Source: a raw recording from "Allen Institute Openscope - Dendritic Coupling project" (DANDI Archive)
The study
Awake, head-fixed mice, free to run on a wheel, watch Gabor-patch sequences or natural movies. They are first habituated to these, and in later sessions the patterns are violated. Two depths of a visual area are imaged at once with a dual-beam two-photon mesoscope, to compare distal apical dendrites with cell bodies.

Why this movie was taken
It is one of many recordings in the collection and was not chosen for what it shows. Female mouse 662470 (Rbp4-Cre;Camk2a-tTA;Ai93, 93 days old), primary visual cortex (V1); GCaMP6f in layer 5 pyramidal neurons, brighter when calcium rises with activity. Left panel: nominal depth 14 µm, aimed at apical dendrites. Right: 347 µm, aimed at cell bodies. A bright cell can ghost at the same spot in the other panel (crosstalk). Gabor sequences ('rotate' block) run throughout: four 0.3 s images, then 0.3 s blank, every 1.5 s. Surprise sequences: 7.8 to 10.5 s and 34.8 to 39.0 s. Recorded running speed is 0 cm/s throughout. The clip is a 50.18 s excerpt of 160 frames, each averaging 3 raw frames (9.5 Hz, so about 0.3 s per frame), which blurs fast events. Motion-corrected and denoised by the authors; contrast fixed separately per panel, so brightness cannot be compared across panels. Scale not recorded; view possibly rotated or mirrored.

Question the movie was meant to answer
Does coupling between apical dendrites and cell bodies depend on how well visual input matches predictions?

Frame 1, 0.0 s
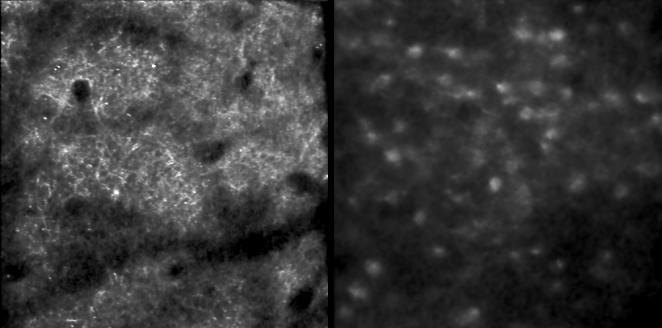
Layer 5 pyramidal neurons span the depth of V1: basal dendrites near the soma collect mostly local and feedforward input, while the apical trunk climbs to a tuft in layer 1, where feedback from higher areas and thalamic input arrive. In other work, coincident tuft and somatic drive triggers dendritic calcium spikes and burst firing, and back-propagating spikes can carry somatic activity up to the tuft. The experiment asks whether this coupling shifts when a learned Gabor sequence is violated, since the tuft may carry predictions, or mismatches with them.

Here the superficial plane is a dense mesh of thin GCaMP6f-filled processes with bright puncta, as expected of intermingled tufts from many neurons. Unlabelled round gaps and a broad dark band are probably blood vessels and their shadows. The deep plane holds scattered, blurred somata, some with short processes, at very different brightness; its dim lower part may lie beneath that vessel.

The mouse is stationary and viewing the expected sequence. A single frame cannot separate firing from resting calcium or strong expression, so the brighter somata, such as the round one near the centre of the field, are only candidates for activity. Nor can any tuft branch be assigned to a soma.

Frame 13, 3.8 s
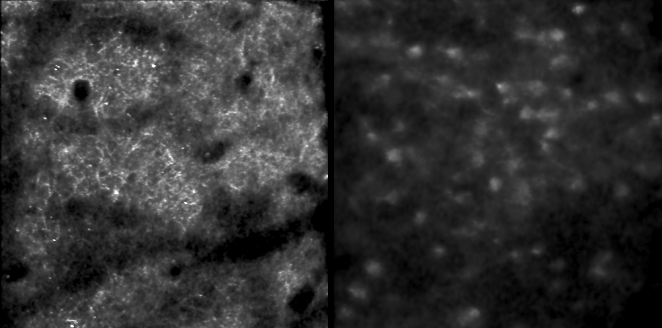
A few layer 5 neurons fire briefly and separately while most somata hold their level, so the expected Gabors evoke sparse activity here. One soma with a pointed outline, in the row of cells above the field's centre, brightens by 1.3 s, stays bright at 1.9 s and is close to its starting level by 3.2 s. A fainter soma above and left of the central round one peaks at 1.9 s and fades more gradually, while one near the top-right corner is up for a single frame at 1.9 s. Such brief rises probably reflect short spike bursts, with GCaMP6f and calcium clearance prolonging the decay. Another soma, at the top edge, is bright at 3.8 s.

The pointed soma does not flare again one 1.5 s sequence later, so its response is not locked to every repeat. The central round soma fades steadily from 0.0 to about 3 s, as expected of calcium clearing after activity just before the clip, though no burst was seen.

The tuft mesh shows no branch-wide event during these flares. The somatic bursts may be too weak to carry calcium up to layer 1, or the cells' own branches may lie outside the plane.

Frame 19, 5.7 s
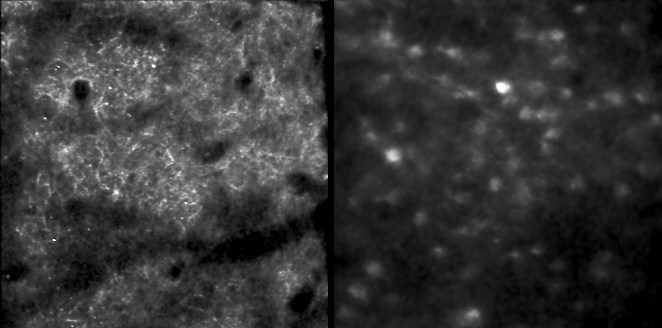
Several layer 5 neurons become active within a few hundred milliseconds of each other, still during expected sequences, so this is ordinary trial-to-trial activity rather than a response to a violation. The soma near the bottom edge brightens by 5.0 to 5.4 s. The one left of centre climbs from 5.4 s, and the pointed soma flares abruptly to become the brightest cell at 5.7 s. Such a steep rise probably reflects a burst of spikes. The top-edge soma dims meanwhile, as calcium is cleared.

The pointed soma's two flares start about 4.1 s apart, short of three full sequences (4.5 s), so they fall on the fourth and third Gabors by 1.5 s counting rather than clearly on the same one. A preference for the later images is possible, but two events cannot separate that from spontaneous firing. Near-synchrony among the cells suggests shared input, though chance overlap is possible.

The tuft mesh shows no comparable surge. Back-propagating spikes may weaken before layer 1, or these cells' own branches may be outside the plane or lost among their neighbours.

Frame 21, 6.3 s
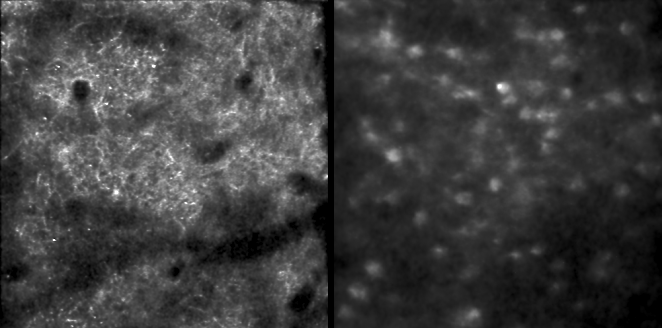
Recovery in some layer 5 neurons now overlaps with fresh firing in others. The pointed soma loses much of its flare by 6.0 s and more by 6.3 s, and the soma left of centre and the one at the bottom edge also fade, with calcium probably being pumped out and buffered while GCaMP6f releases its bound ions. Counting back in 1.5 s steps from the surprise at 7.8 s, this decline runs through the late images and blank of an expected sequence, so loss of visual drive may contribute, but indicator decay alone could explain it.

A soma with short processes near the upper left is meanwhile climbing steeply by 6.3 s, and a faint soma below and left of the central one brightens too, probably with new spikes.

As the pointed soma dims, a compact spot stays bright on its edge, and a dimmer neighbour emerges from its glare. The spot may be a process, a second structure or a calcium-independent inclusion, so the "pointed" outline may not belong to one cell.

Diffuse signal rises in both planes from 5.7 to 6.3 s. That fits many processes and out-of-focus cells becoming slightly more active together, though a change in optical clarity shared by both planes is possible. No single tuft branch stands out.

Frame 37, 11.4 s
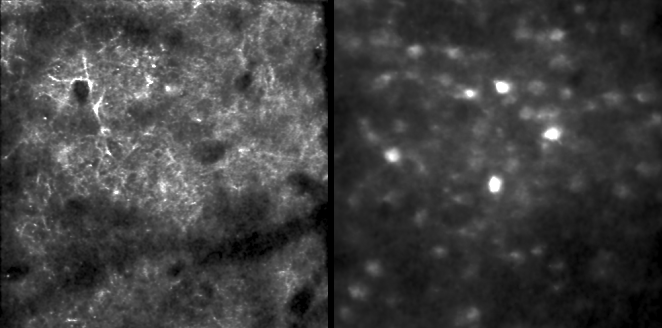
Layer 5 fires in two bouts separated by a lull, and the first begins before any violation. From 6.6 to 7.6 s, still in expected sequences, cells flare in quick succession: the upper-left soma, one toward the lower left, one at the right of the pointed cell's group, then the pointed soma's left-hand neighbour and the soma left of centre. Branches left of the upper-left vessel gap and above it light up at 7.3 to 7.6 s, so tuft and somata are active together.

The surprise sequences start at 7.8 s within this bout. At 8.2 to 8.8 s further cells join, including one in the dim lower region, and the soma left of centre surges again. At 8.8 s layer 1 branches near the upper-left edge light up, fading by 9.8 s. In a related version of this task only the fourth image is replaced (PMC10192216); if so here, the first unexpected image came at about 8.7 s and could have helped drive this burst. The second surprise sequence draws no such burst, and the activity had already begun, so spontaneous firing remains as likely.

Between 11.1 and 11.4 s, after expected images resume at 10.8 s, the central round soma, the pointed soma, its left-hand neighbour and a cell to their right flare together. Several connected-looking branches beside the vessel gap light up with them, probably one neuron's tuft carrying a dendritic spike or back-propagated burst. Coupling is plausible, but no soma can be matched. Round patches over bright somata are probably crosstalk.

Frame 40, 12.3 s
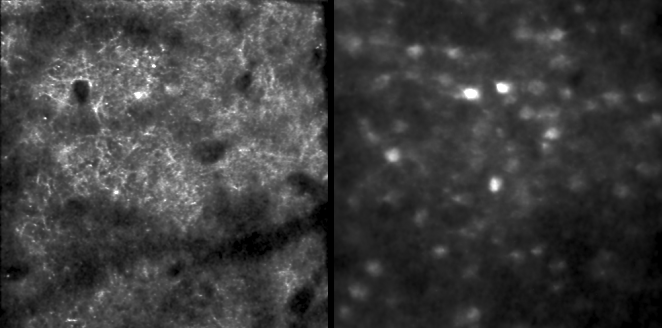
The cells that fired together are now falling out of step, so their shared activity was brief and did not spread as a sustained network state. The pointed soma peaks at 11.7 s and then dims, the soma to its right loses most of its flare by 12.0 s, and the central round soma fades more slowly. These differences could reflect when each cell stopped spiking, its calcium load or its clearance rate.

The pointed soma's left-hand neighbour instead surges at 12.3 s, probably with a new spike burst. Counting in 1.5 s steps, the next sequence starts about now, so its first image may have contributed, though spontaneous firing is equally possible.

The tuft branches beside the vessel gap stay bright through 11.7 s, then largely fade by 12.3 s. Their fall resembles the right soma's, but shared timing does not establish that they belong to one cell. The neighbour's surge brings no branch-wide tuft event; the round layer 1 patch directly over it is probably crosstalk.

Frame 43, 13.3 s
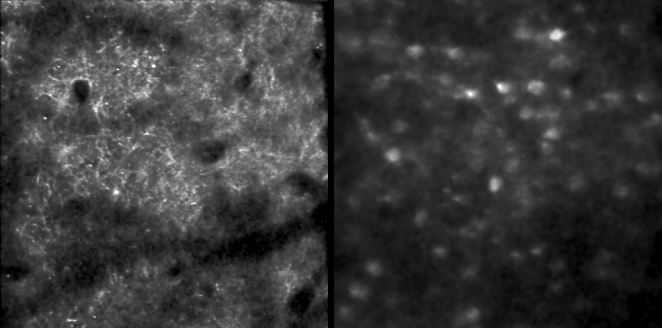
Layer 5 activity now passes from cell to cell within one expected sequence instead of recurring as a joint event. The soma next along the row to the right of the pointed cell rises at 12.6 s, peaks at 12.9 s and loses most of that signal by 13.3 s, a rapid fall that suggests a brief burst. A soma in the topmost row, not the top-edge cell that was bright at 3.8 s, brightens at 12.9 s and is still bright at 13.3 s. By 1.5 s counting, these rises fall around the second and third images, so the cells may prefer different Gabors, but one pass cannot exclude spontaneous firing.

The pointed soma's left-hand neighbour dims steadily from 12.3 s, leaving a small bright core, while the central round soma declines slowly, probably as calcium clears.

The layer 1 patch over that neighbour fades along with it, strengthening the crosstalk reading. The tuft mesh shows no branch-wide event during the new somatic flares, so somatic firing here has no visible tuft counterpart, though the cells' own branches may lie outside this plane.

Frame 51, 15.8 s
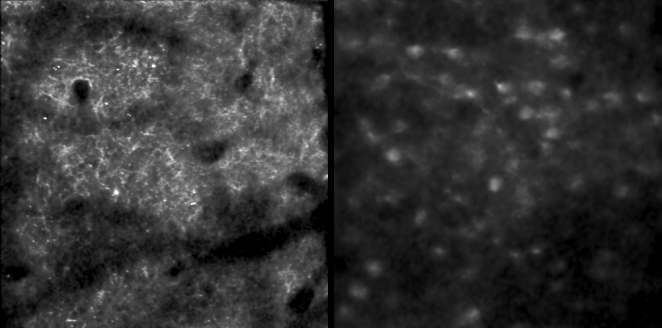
The layer 5 population now goes quiet, and calcium from the earlier firing drains away. The topmost-row soma loses most of its flare by 14.2 s, and the pointed soma's left-hand neighbour fades over the same period; both slow as they near baseline, probably as pumps and buffers return calcium to rest. By 1.5 s counting, one full expected sequence runs from about 13.8 to 15.3 s, yet no followed soma flares clearly during its images. The same familiar images therefore do not reliably drive these cells, which weakens the idea of fixed image-locked responses.

The exception is another soma farther left in the topmost row, which brightens from 15.2 s, around the blank, and is much dimmer by 15.8 s, suggesting a brief burst that the next sequence is unlikely to have started.

The central and left somata keep sinking toward their resting glow, losing roughly two thirds or more of their remaining signal, so their slow tails are clearance rather than continued firing. In layer 1, residual brightness in branches below the vessel gap fades gradually, with no new branch-wide event, so the quiet somatic period has no tuft activity to compare.

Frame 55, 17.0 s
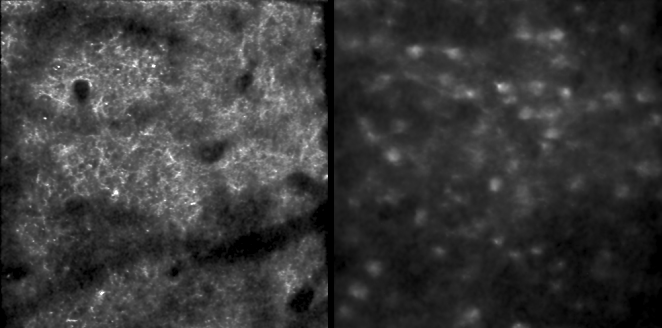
Layer 5 begins to stir again after its quiet spell, with a few separate cells rather than the joint flare seen earlier. The compact soma farther right along the pointed cell's row rises by 16.7 s and is brighter at 17.0 s, a climb that probably reflects renewed spiking. A small spot below the central soma, perhaps a small or partly out-of-plane cell, jumps at 17.0 s, while a diffuse soma near the right edge gains more gently. By 1.5 s counting, the first rise begins around the blank, before the next sequence starts at about 16.8 s, so that sequence's first image is unlikely to have started it; a delayed response or spontaneous firing fits better.

The central and left somata stay nearly steady, as at rest. In layer 1, a short process near the lower edge brightens at 17.0 s without a bright soma at the matching deep position, which argues against crosstalk and suggests local dendritic calcium, though one frame is thin evidence. No branch-wide tuft event accompanies the somatic rises.

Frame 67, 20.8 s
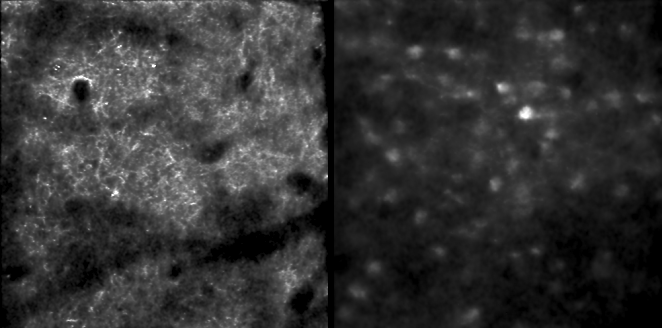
The pointed layer 5 neuron now fires two separate bouts during expected sequences, and a wave of small dendritic events spreads through layer 1 around the second. The soma is very bright at 17.7 s, decays through 18.9 s, flares again by 19.6 s and nears its starting level by 20.8 s. By 1.5 s counting, the two rises start at about the third and fourth Gabors, as did its flares at 1.3, 5.7 and 11.4 s. That fits a preference for later images, though the cell skips many sequences, so spontaneous firing remains possible.

A cell at the right edge peaks alone at 18.6 s. Two diffuse cells below the pointed soma brighten around 19.6 s, a small and brief overlap that suggests shared drive. The soma just below and right then rises at 20.2 s and peaks at 20.5 s as the pointed cell fades, so the two are not locked together.

From 19.6 to 20.5 s, short branches and puncta light up across much of the tuft mesh, and a curved branch bordering the upper-left vessel gap peaks at 20.5 s and is dimming by 20.8 s. Most have no bright soma at the matching deep position, so dendritic calcium fits better than crosstalk. So many scattered sites suggest shared input to many tufts, with fewer somata firing strongly. The first pointed flare brings no comparable tuft event, giving no consistent coupling.

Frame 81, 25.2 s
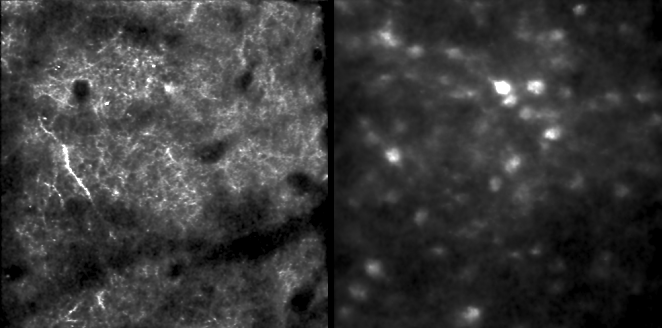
Layer 5 moves abruptly from quiet to the broadest joint activity so far, now with strong dendritic signals in layer 1. The soma that peaked at 20.5 s is much dimmer by 21.5 s, and the population stays calm through 24.3 s. At 24.6 s a few cells lead: one near the upper left, one toward the lower left, the pointed soma and its dim neighbour just below. The pointed soma is near its peak by 24.9 s. By 25.2 s its neighbour to the right in the row, the soma left of centre, the bottom-edge soma, the cell just up and right of the central round soma and others join. The central round soma itself stays quiet, so the drive is broad but selective.

By 1.5 s counting, these rises spread from the second to the fourth images of an expected sequence. Joint events therefore need no violation, which weakens a surprise-specific reading of the 11.4 s event; shared input or an internal state shift is plausible.

In layer 1, a long dendrite and branches near the upper and lower edges light up together at 25.2 s, probably through dendritic or back-propagated spikes. Their elongated shapes argue against crosstalk, unlike the round patch over the pointed soma. This coincidence supports coupling at population level, but no branch can be matched to a soma.

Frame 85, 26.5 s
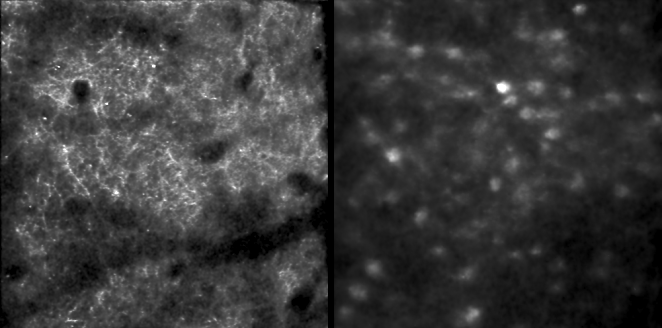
The joint event peaks at 25.6 s and then breaks up, so the shared drive was again brief. The soma left of centre, the bottom-edge soma, the cell just up and right of the central round soma and two cells right of the pointed one all crest together and dim by 25.9 s, near the blank before the next sequence at about 25.8 s. The pointed soma stays high longer, probably because it took on more calcium or kept spiking. A faint soma above the bottom-edge one appears only at 26.2 s, separately, and the top-edge cell brightens again at 26.5 s.

The long layer 1 dendrite also peaks at 25.6 s, lighting further along its length, and largely fades by 26.2 s; a thin dendrite clears calcium quickly. It lies almost directly over the left soma, so it could look like that cell's. But that soma was at least as bright at 8.8 to 9.8 s while the long dendrite stayed near its resting level, with only a round patch over the cell. Either the dendrite belongs to another neuron or its coupling to this soma varies. The soma's brief tail at 25.6 s follows the dendrite's course and may be its ghost in the deep plane.

A different short branch brightens at 25.9 to 26.2 s as the somata fall, suggesting independent local activity.

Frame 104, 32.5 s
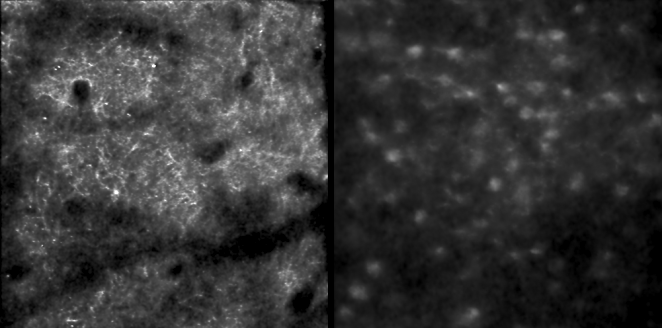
The layer 5 population settles after the joint event, with calcium draining out over seconds and only isolated cells firing. The pointed soma fades fastest until 28.4 s, then levels off by about 30 s with the same compact bright core left after its earlier flare. That core is probably resting signal or a calcium-independent inclusion. The soma left of centre dims more gradually. A few cells between the bright ones rise briefly at 27.2 to 27.5 s, and a soma in the topmost row flares alone at 28.7 s. Otherwise expected sequences pass without a strong flare in the followed cells, again showing that familiar Gabors do not reliably drive them.

Diffuse signal between the deep somata rises at 27.5 s, and layer 1 brightens with it at scattered puncta, including beads toward the lower left. The joint rise suggests a weak, widespread input to dendrites and out-of-focus cells. A second, smaller diffuse rise in both planes at 31.3 to 31.6 s includes a slight brightening of the central round soma.

The long layer 1 dendrite does not light up again. A compact spot beside the central vessel gap lights at 31.6 s and is gone by 32.5 s. No bright soma lies at its matching deep position, so local dendritic calcium is likelier than crosstalk.

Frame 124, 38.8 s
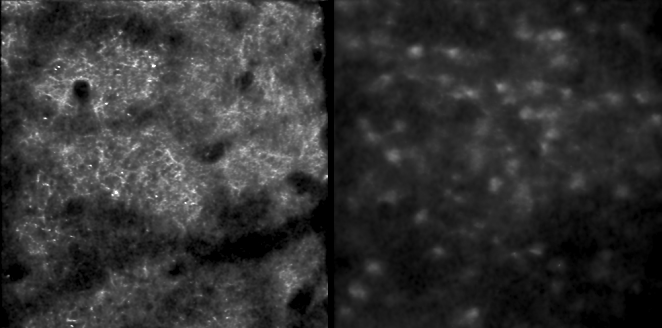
Most layer 5 neurons stay quiet through this second surprise, so the violation does not recruit the followed somata as a group. A soma at the right edge rises steeply at 34.1 s, peaks at 34.4 s and fades by 36.6 s; it starts about 0.7 s before the surprise sequences begin at 34.8 s, so the violation did not evoke it. Two weak, isolated rises follow: a diffuse soma right of centre at 36.3 s and a faint soma below the one left of centre at 37.6 to 37.9 s, both over within about half a second. If only the fourth image is replaced, as in a related design (PMC10192216), unexpected images would fall at about 35.7, 37.2 and 38.7 s, and none draws a shared response.

Layer 1 holds the clearest event. A row of beads toward the lower left, slowly brightening since about 33.8 s, peaks at 36.6 s and is much dimmer by 38.8 s, while a few scattered puncta brighten. The beads probably belong to one thin dendrite taking up calcium. No bright soma matches their deep position, arguing against crosstalk. In other V1 recordings almost every tuft event has a somatic counterpart (PMC6974354), so the parent soma probably lies outside this plane or field, though local synaptic input is possible. Similar isolated events occurred during expected sequences.

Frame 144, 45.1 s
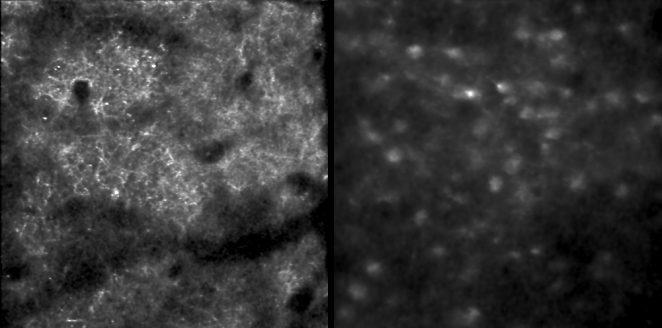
Familiar sequences return after the second surprise and the layer 5 population stays mostly quiet, with no joint flare like the one that followed the first surprise. That weakens the idea that the returning pattern itself triggers a shared response. The beaded layer 1 dendrite and scattered puncta lit during the surprise sink back toward rest, as expected when calcium is cleared.

Single cells then fire separately. A small soma in the dim lower region is bright at 41.0 s and back near baseline by 42.0 s, probably after a brief burst. The pointed soma's left-hand neighbour, weak at 42.9 s, flares strongly by 44.2 s, falls most of the way back by 44.8 s and rises again at 45.1 s. Its two pulses, about 1.2 s apart, suggest two short bursts rather than sustained firing. The pointed soma itself brightens only slightly, so these near neighbours are not driven together.

Neither pulse brings a clear branch-wide tuft event; a faint rise over the flaring cell at 44.2 s is probably crosstalk. By 45.1 s, fine layer 1 processes to the right of the upper-left vessel gap look slightly brighter, close to that cell's ghost, so this does not establish coupling.

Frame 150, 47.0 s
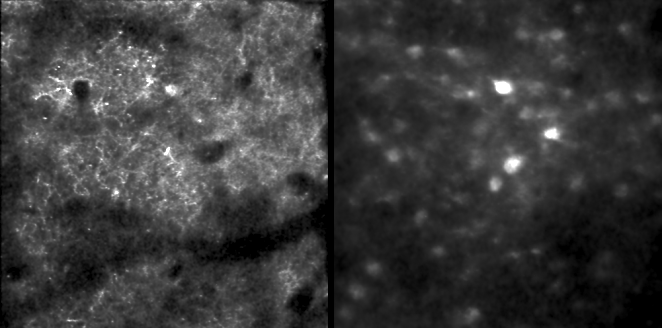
The layer 5 population ends its quiet spell with a cluster of bursts that build over about a second, again during expected sequences, so joint activity needs no recent violation. The left neighbour of the pointed soma peaks at 45.5 s and then fades. The central round soma jumps at 45.8 s and decays from 46.4 s, and a cell near the top-right corner peaks at 46.1 s. The pointed soma rises at 46.1 s, again near the third Gabor by 1.5 s counting, and stays very bright, which suggests continued spiking. The cell just up and right of the central soma rises strongly at 46.1 s and one farther right more modestly; both dip, then flare together at 47.0 s, when the next sequence's first image is due. Two pulses at different images suggest shared input more than fixed image preference.

In layer 1, small puncta brighten at 45.8 to 46.1 s, then branches left of the upper-left vessel gap light up at 47.0 s, as does a short forked branch. The branches coincide with the paired flare, not with the pointed soma's rise. Coupling is plausible, but no parent soma can be assigned. The round patch over the pointed soma follows that cell's brightness and is probably crosstalk.

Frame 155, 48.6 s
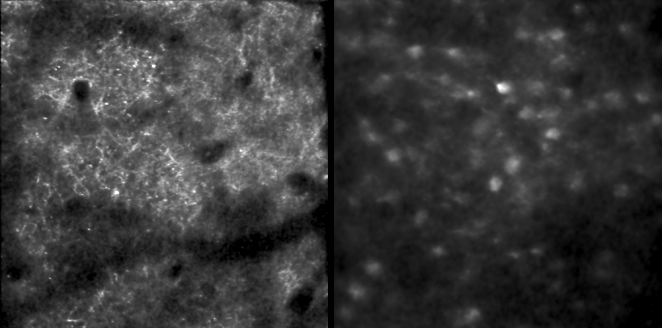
The layer 5 burst cluster now ends, with calcium clearing from its members at different rates. The right-hand cell of the paired flare is already fading at 47.3 s, while its partner, just up and right of the central round soma, still climbs slightly before dropping by 47.7 s, probably because it kept spiking a little longer. The pointed soma fades more slowly and again leaves a compact bright spot on its edge. By 1.5 s counting, most of this decline runs through an expected sequence, including its third Gabor, so loss of visual drive cannot be the main cause and that image does not reliably drive the pointed cell. The central round soma, which led the cluster, keeps draining slowly. A separate soma toward the lower left fires alone at 48.0 s.

In layer 1, the branches around the vessel gap and the forked branch dim by 47.3 s and largely vanish by 47.7 s. The fork fades while the still-climbing soma peaks, and it does not lie over that cell, which argues against simple crosstalk; faster clearance from thin dendrites could explain the difference even if the events were coupled. The round patch fades with the pointed soma, consistent with crosstalk.

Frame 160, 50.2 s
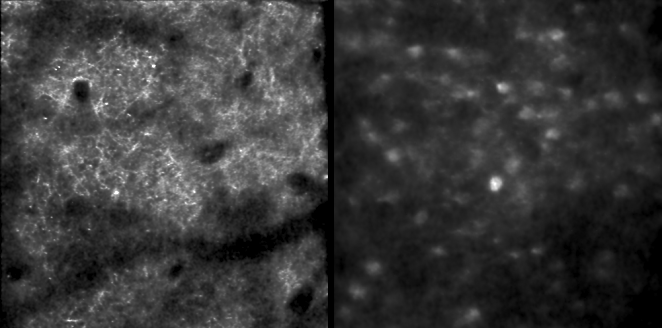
The layer 5 population keeps settling after its burst cluster until one cell breaks the quiet. The pointed soma dims quickly until about 49.2 s and then more slowly, still with its compact bright core, and the cells that flared with it fade alongside. All probably reflect calcium clearance without new bursts. The bottom-edge soma gives a small, brief rise at 49.3 s.

The central round soma, which burst at 45.8 s and had been draining since, jumps at 50.2 s to become the brightest cell. So steep a rise suggests a new short burst. By 1.5 s counting, it falls around the first or second image of a new expected sequence, but the same cell only decayed through the previous one, so visual drive is unproven, and the clip ends before its decay.

Its neighbours do not join in, unlike the earlier clusters, and the tuft mesh shows no branch-wide event, only a faint patch over the cell that is probably crosstalk. Somatic firing can therefore occur without visible tuft activity here, though this cell's tuft may lie outside the plane or signal later. A short layer 1 process near the lower right lights alone at 49.6 s, an equally unpaired tuft event. Two surprises and unmatched branches leave the coupling question open.

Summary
Layer 5 pyramidal neurons combine input near the soma with feedback reaching their layer 1 tufts. Here GCaMP6f reports calcium at both depths in a stationary mouse. Most somata held a steady glow, while individual cells fired brief bouts with decays lasting up to seconds. The pointed soma flared near 1.3, 5.7, 11.4, 17.7, 19.6, 25 and 46.1 s, each time starting on the second to fourth Gabor by 1.5 s counting, but it skipped most sequences. Joint somatic activity came at 6.6-8.8 s, beginning before and running into the first surprise, at 11.1-11.4 s just after it, and at 24.6-25.6 s and 45.8-47.0 s during expected sequences. Layer 1 branches lit with each. At 19.6-20.5 s many small tuft sites lit while only a few somata fired. Quiet spells lay between. During the second surprise a beaded dendrite brightened while most somata stayed quiet. At 50.2 s the central round soma fired alone.

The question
This movie does not answer whether coupling depends on prediction. It does show that the two depths tend to be active together: event counts in the tuft plane and the soma plane rose and fell together (correlation about 0.7, far above time-shifted data), even with regions over active somata left out to remove crosstalk. This is a population link, not coupling within an identified cell. It held mostly outside the surprises. The first surprise overlapped a cluster that had already begun, although its burst near 8.8 s could fit a replaced fourth image; the second recruited no group. Each compartment also acted alone: a layer 1 dendrite at 36.6 s, and the central soma at 50.2 s. In other V1 work nearly all tuft events have a somatic partner, about 40% of somatic events fade before the tuft, and visual stimulation does not change this (PMC6974354), which fits soma-only flares here. Two surprises, unmatched branches, crosstalk and 0.3 s averaging prevent a verdict.

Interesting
1. Groups of somata flared together without running. The 25 s event, about a dozen cells starting within roughly a second, exceeded what shuffling each cell's timing produced; the smaller clusters did not clearly do so one by one. Brief arousal or shared local input could drive this. I am sure of the overlap at 25 s, unsure of the cause. Aligning events to pupil and face video would test it.

2. Branches around the upper-left vessel gap lit at 7.6, 11.4, 20.2-20.8 and 47.0 s, but only partly the same ones: the left-hand branch at 7.6 and 47.0 s, those above and below the gap mainly at 11.4 s, the curved one most strongly at 20.5 s. Several neurons probably share the site, or one tuft is recruited in parts. Moderately sure of the differences; unsure of identity. Sparse labelling and tracing to the soma would decide.

3. The long layer 1 dendrite that fired at 25.6 s lies over the soma left of centre, yet stayed dark when that soma was at least as bright at 8.8-9.8 s. It may belong to another cell, or its coupling may vary between bursts. Low confidence either way. Tracing the trunk between the two planes would settle it.

